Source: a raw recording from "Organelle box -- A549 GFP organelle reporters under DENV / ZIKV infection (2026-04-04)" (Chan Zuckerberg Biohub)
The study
Live A549 human lung adenocarcinoma cells, each well carrying one GFP-tagged organelle marker, were imaged in 3D every 6 hours on a spinning-disk confocal, either uninfected or infected with Dengue or Zika virus, one well per condition for this marker.

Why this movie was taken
It is one of nine fields of the uninfected control well (D1) for the EDC4 marker, a reference for the Dengue (D2) and Zika (D3) wells. Nobody chose it for what it shows; it may be uneventful. Left panel: GFP-tagged EDC4, a marker for P-bodies, as a maximum projection that may not span the whole cell depth, reduced in size, gamma 0.7, fixed contrast; the brightest parts can saturate. Right panel: label-free phase of the same field, one plane, reconstructed from brightfield. Scale 0.352 µm per pixel. Only five frames, at 0, 6, 12, 18 and 24 h after the first; cells can move, divide or detach unseen between them. No virus was added to this well. Bleaching, drift and focus are not corrected. Fields of one well may overlap and are not independent replicates.

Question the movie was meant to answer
In uninfected cells, what do the EDC4 signal and its distribution, and cell number, shape and arrangement, look like over 24 h, and does any of it change?

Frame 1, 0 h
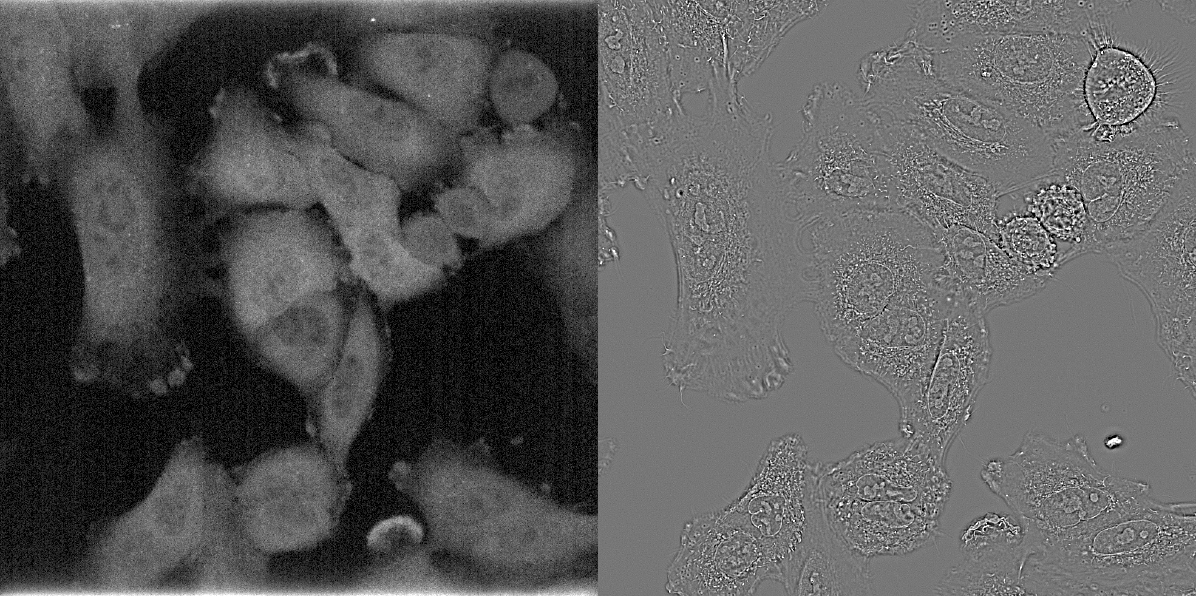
A549 cells are flat, motile lung carcinoma cells, and here they report one part of their mRNA turnover machinery. EDC4 is the scaffold that holds the decapping enzyme DCP2 and its activator DCP1 together. From other work, EDC4 exchanges between a dispersed cytoplasmic pool and P-bodies, condensates of translationally repressed mRNA and decay factors, whose number and size shift with translation, stress and cell cycle. Flaviviruses can disturb P-bodies, so this virus-free well shows how much they vary on their own.

At the start, most detectable EDC4-GFP is dispersed: signal fills the cytoplasm, and only sparse, tiny puncta, plausibly P-bodies, rise above the noise. Nuclei are only slightly dimmer, though cytoplasm above and below them, or autofluorescence, may contribute.

The cells form loose, subconfluent groups, leaving about a quarter of the substrate open. The elongated cell extends a broad, thin lamella whose ruffled margin carries signal-filled knobs, more likely thick folds of cytoplasm than P-bodies. One rounded cell, tethered by radiating retraction fibres, is already in mitosis, at or near metaphase: its chromosomes form a bar across the middle, and EDC4-GFP is dimmer along it. Although rounded, it is dimmer than most flat neighbours, so cells probably differ in how much EDC4-GFP they carry as well as in thickness. Two small, blebbed round cells lie side by side; they could be new daughters or dying cells, and one frame cannot decide.

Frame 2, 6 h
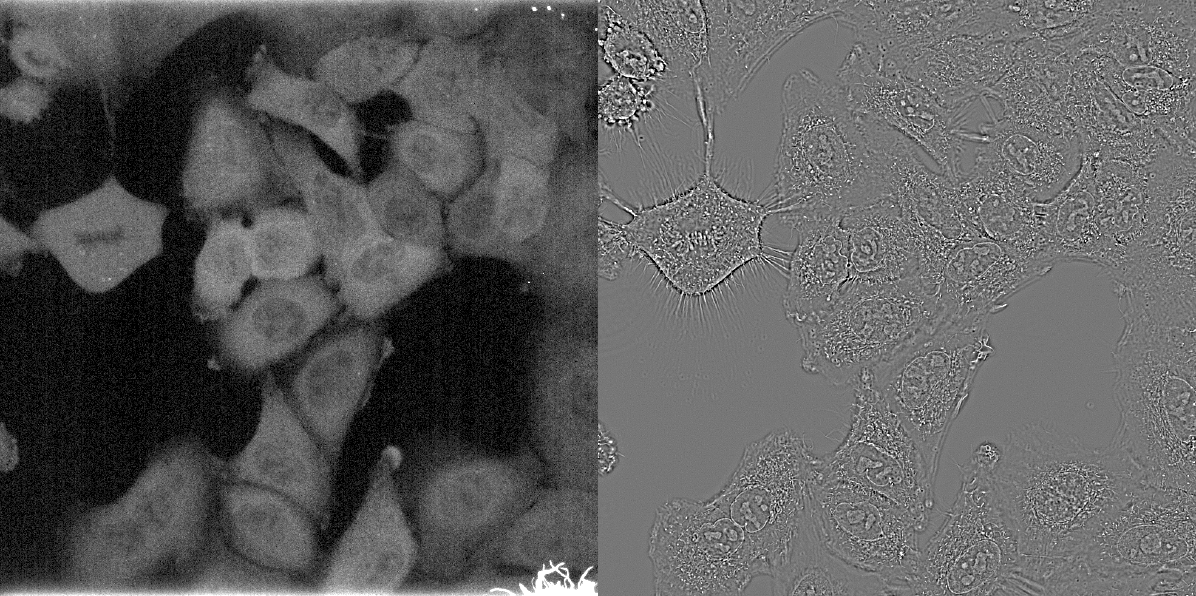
The culture is proliferating. One cell is now in metaphase: its EDC4-GFP fills the whole body except for a narrow bar, the aligned chromosomes excluding the protein. With the nuclear envelope broken down, the nuclear dimming seen in interphase neighbours is gone. It is only partly rounded, still held by retraction fibres and thick tethers, and may be the elongated cell after withdrawing its lamella, though six hours leave identity uncertain. P-bodies are known to disperse around mitotic entry and return as it ends [PMC3534667]; this cell keeps one or two tiny puncta, but interphase cells had so few that no dissolution can be claimed.

Beyond it, at the field's edge, two small, blebbed, rounded cells touch. One encloses a compact chromatin mass that excludes EDC4, so they are probably sisters leaving mitosis.

In the central group, two compact, bright cells now abut where one large cell lay, probably its daughters. They are about as bright as that cell was, so their signal may be inherited rather than a product of their compact shape. The rounded cell and blebbed pair from 0 h are gone, with flat cells in that area. This favours division and respreading, although detachment is possible.

EDC4 remains mostly diffuse. The saturated filaments at the bottom edge have no cellular counterpart in phase and are probably debris.

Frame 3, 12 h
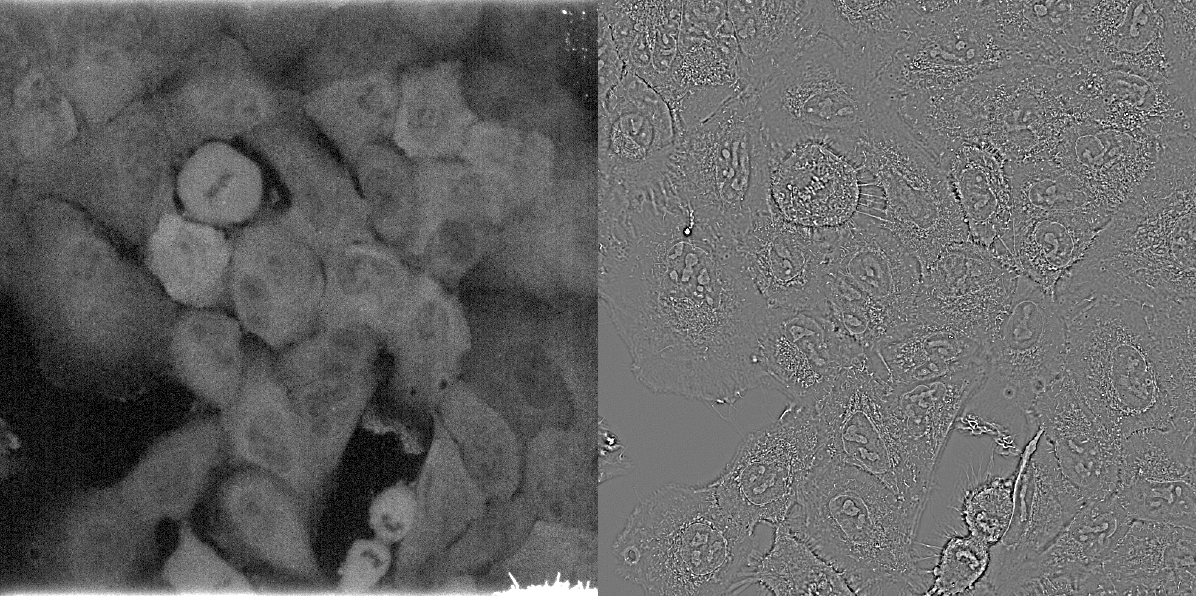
The culture keeps dividing and is closing its gaps: open substrate falls from about a sixth of the field at 6 h to about 4%, the fastest closure so far. A new metaphase cell has rounded up among its neighbours, more completely than the 6 h one, with a few retraction fibres. Its EDC4-GFP again fills the cell except for the chromosome plate. Near the lower edge, two small round cells meet at a narrow waist, each with a chromatin bar excluding EDC4. They are probably sisters in late anaphase or telophase, so this scaffold stays cytoplasmic and is shared between both daughters. Their blebbed, rounded form makes the daughter reading of the 0 h pair more plausible but not proven.

The 6 h metaphase cell is no longer recognisable; broad flat cells now cover that substrate, one spreading a wide lamella. Division followed by respreading probably contributed, along with migration.

EDC4 remains diffuse, with very few puncta and no clear P-body increase. Compact and mitotic cells are among the brightest and spread ones dimmer, which fits thickness, but the rounded metaphase cell at 0 h was dim, so differing EDC4-GFP content probably contributes too. Haze from focus could hide small puncta.

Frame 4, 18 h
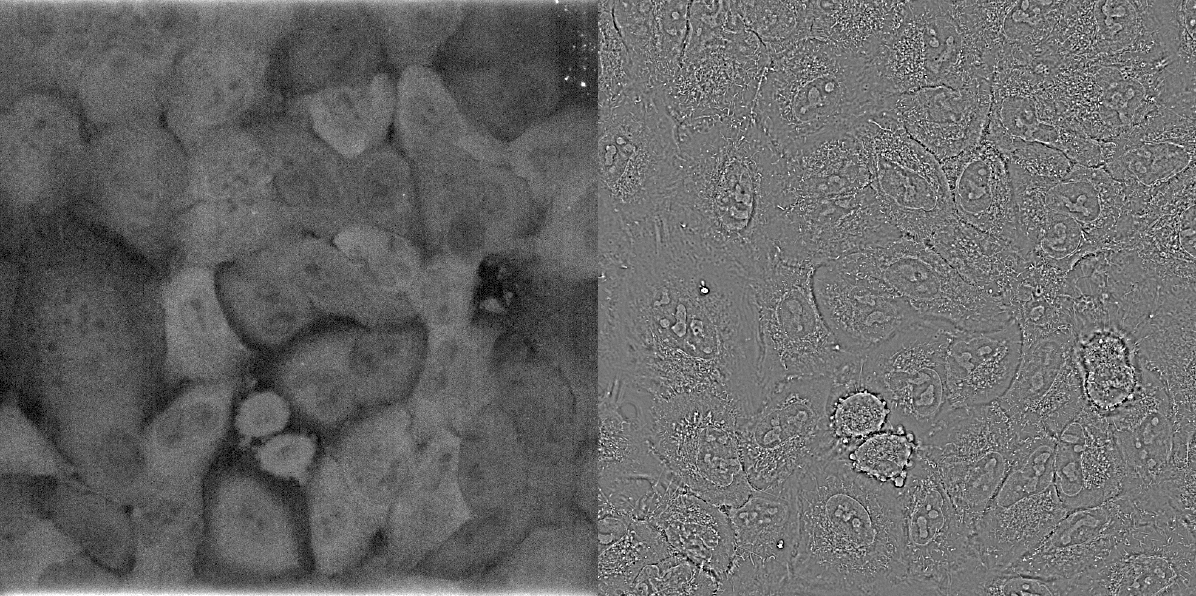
The culture has reached near-confluence: the last openings of 12 h are now covered by cells in both channels, through spreading, migration and added daughters. The broad flat cell at the left has probably contributed by extending into the neighbouring gap.

Division continues. Two small, round, EDC4-bright cells touch in the central group, probably sisters after cytokinesis. Neither shows the crisp chromatin bar of the 12 h pair, and the lower one has only a faint dim centre, which suggests decondensing chromatin and re-forming nuclei. Their cortex is blebbed, as is common at mitotic exit, though apoptosis is not excluded. The 12 h metaphase cell and pair are no longer recognisable; flat cells occupy those sites.

A two-lobed rounded body at the right, dividing or dying, has no matching rounded profile in EDC4-GFP. It may sit on top of the layer, outside the projected depth, or carry little of the tagged protein.

EDC4 stays diffuse with rare puncta, so crowding has not visibly induced P-bodies.

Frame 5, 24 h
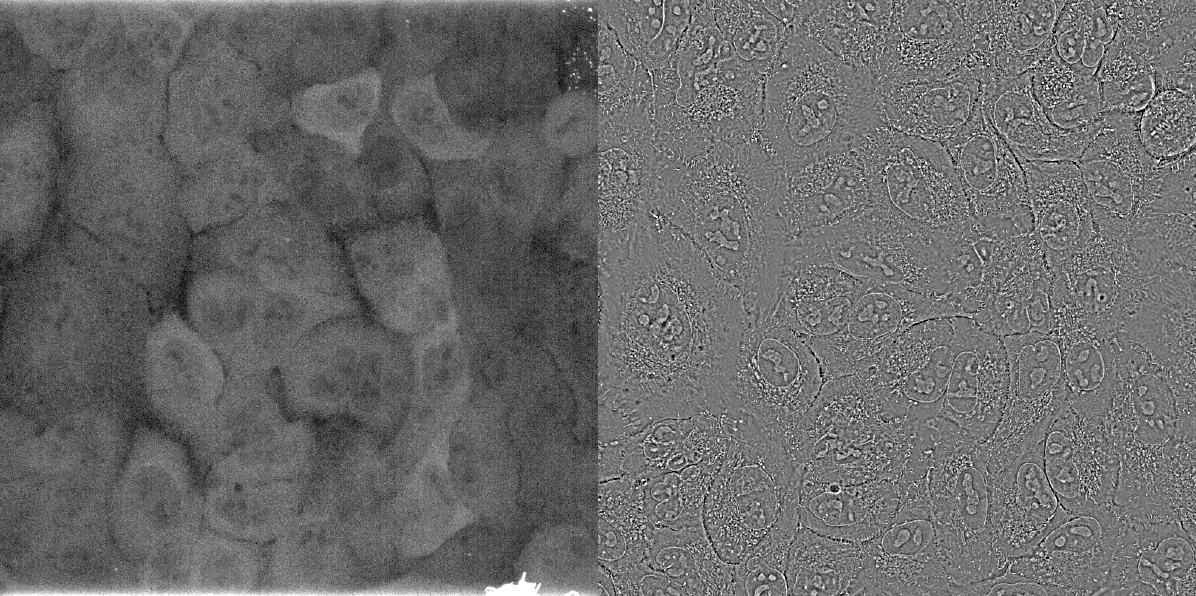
The cells now form an almost continuous monolayer, and division has not stopped. The rounded cell at the upper right edge is in metaphase: its chromosomes form a central plate, and EDC4-GFP fills the rest of the cell but is reduced along that plate. Mitosis is therefore still being entered in the crowded layer, so crowding has not shut off division completely; whether it has slowed cannot be judged from so few cells.

The blebbed, EDC4-bright pair of 18 h is gone and flat cells occupy its site, so re-adhesion and spreading as daughters is the likeliest outcome, though unseen detachment remains possible. Two small neighbouring nuclei lie where the two-lobed body was. They may be its daughters, but their cells differ in EDC4 brightness, so this is uncertain.

Two angular bright cells near the top apparently persist from 18 h at nearly unchanged brightness among dimmer neighbours, supporting lasting expression differences as well as thickness.

EDC4 remains dispersed, with dimmer nuclei, nucleolus-like dark patches and rare tiny puncta. Over 24 h, this uninfected field shows division and gap closure without a resolvable P-body response; noise and focus could still hide small ones.

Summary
EDC4 scaffolds the mRNA-decapping machinery. From other work, it exchanges between a dispersed cytoplasmic pool and P-bodies, condensates of repressed mRNA and decay factors. Here the detectable EDC4-GFP stayed mainly dispersed from 0 to 24 h, with rare puncta that were only plausibly P-bodies.

Around that steady pattern, the culture grew. At 0 h, loose groups of A549 cells left about a quarter of the substrate open. Cells at or near metaphase at 0, 6, 12 and 24 h had less EDC4 signal along their chromosome plates, and a probable late-mitotic pair at 12 h held it in both cells, so division shares the diffuse pool. Probable post-division pairs at 6 and 18 h were later replaced by flat cells. Spreading, migration and added daughters closed the gaps mainly between 6 and 12 h, leaving about 4% open, and the layer was almost continuous by 18 to 24 h, with division still under way. The six-hour intervals leave individual fates inferred.

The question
Largely answered for this field. Sparse groups became a near-continuous layer, and plates at four of five times show division directly. Visible nuclei rose from roughly 25 to over 50 by eye; migration into the field contributed. Cells shifted from lamella-bearing or elongated shapes to packed, mostly flat ones. EDC4 remained diffuse, with dimmer nuclei, and its typical signal within cells did not change measurably. Distinct puncta did not increase and if anything became rarer, though bleaching, focus and haze could hide small ones or mask a change. Another field of this well contains a cell with unmistakable bright puncta at every time, so large P-bodies would have been detectable here and the well varies from cell to cell. This says nothing about any virus effect.

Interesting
1. Nucleolus-like patches look darker than the surrounding nucleus, clearest at 18 h in the large left cell. Overlying cytoplasm alone would not outline nucleoli, so some signal is probably nucleoplasmic: EDC4-GFP, cleaved GFP or autofluorescence. In another field of this well, where the focus lies differently, nucleus-like ovals with dark nucleolus-like holes hold most of the signal at 18 h. Moderate confidence. Test with z-sections, untagged cells, and anti-GFP and anti-EDC4 blots.

2. EDC4 brightness differs between cells beyond thickness: the rounded metaphase cell at 0 h was dimmer than most flat neighbours, whereas the 12 h one was bright. Two angular bright cells kept their brightness from 18 to 24 h, and the compact pair at 6 h matched its probable bright mother. This suggests lasting, perhaps inherited, expression. Moderate for heterogeneity, low for inheritance. Test with frequent lineage imaging and a volume marker.

3. Two adjacent nuclei appear to share one cell outline in the central group at 18 and 24 h. This may be one binucleate cell after failed cytokinesis, or two cells with an unresolved border. A similar two-nucleus outline in the lower group at 0 h was replaced by two bordered cells at 6 h, so unresolved borders do occur. Low confidence. Test with membrane and DNA labels and imaging every few minutes.

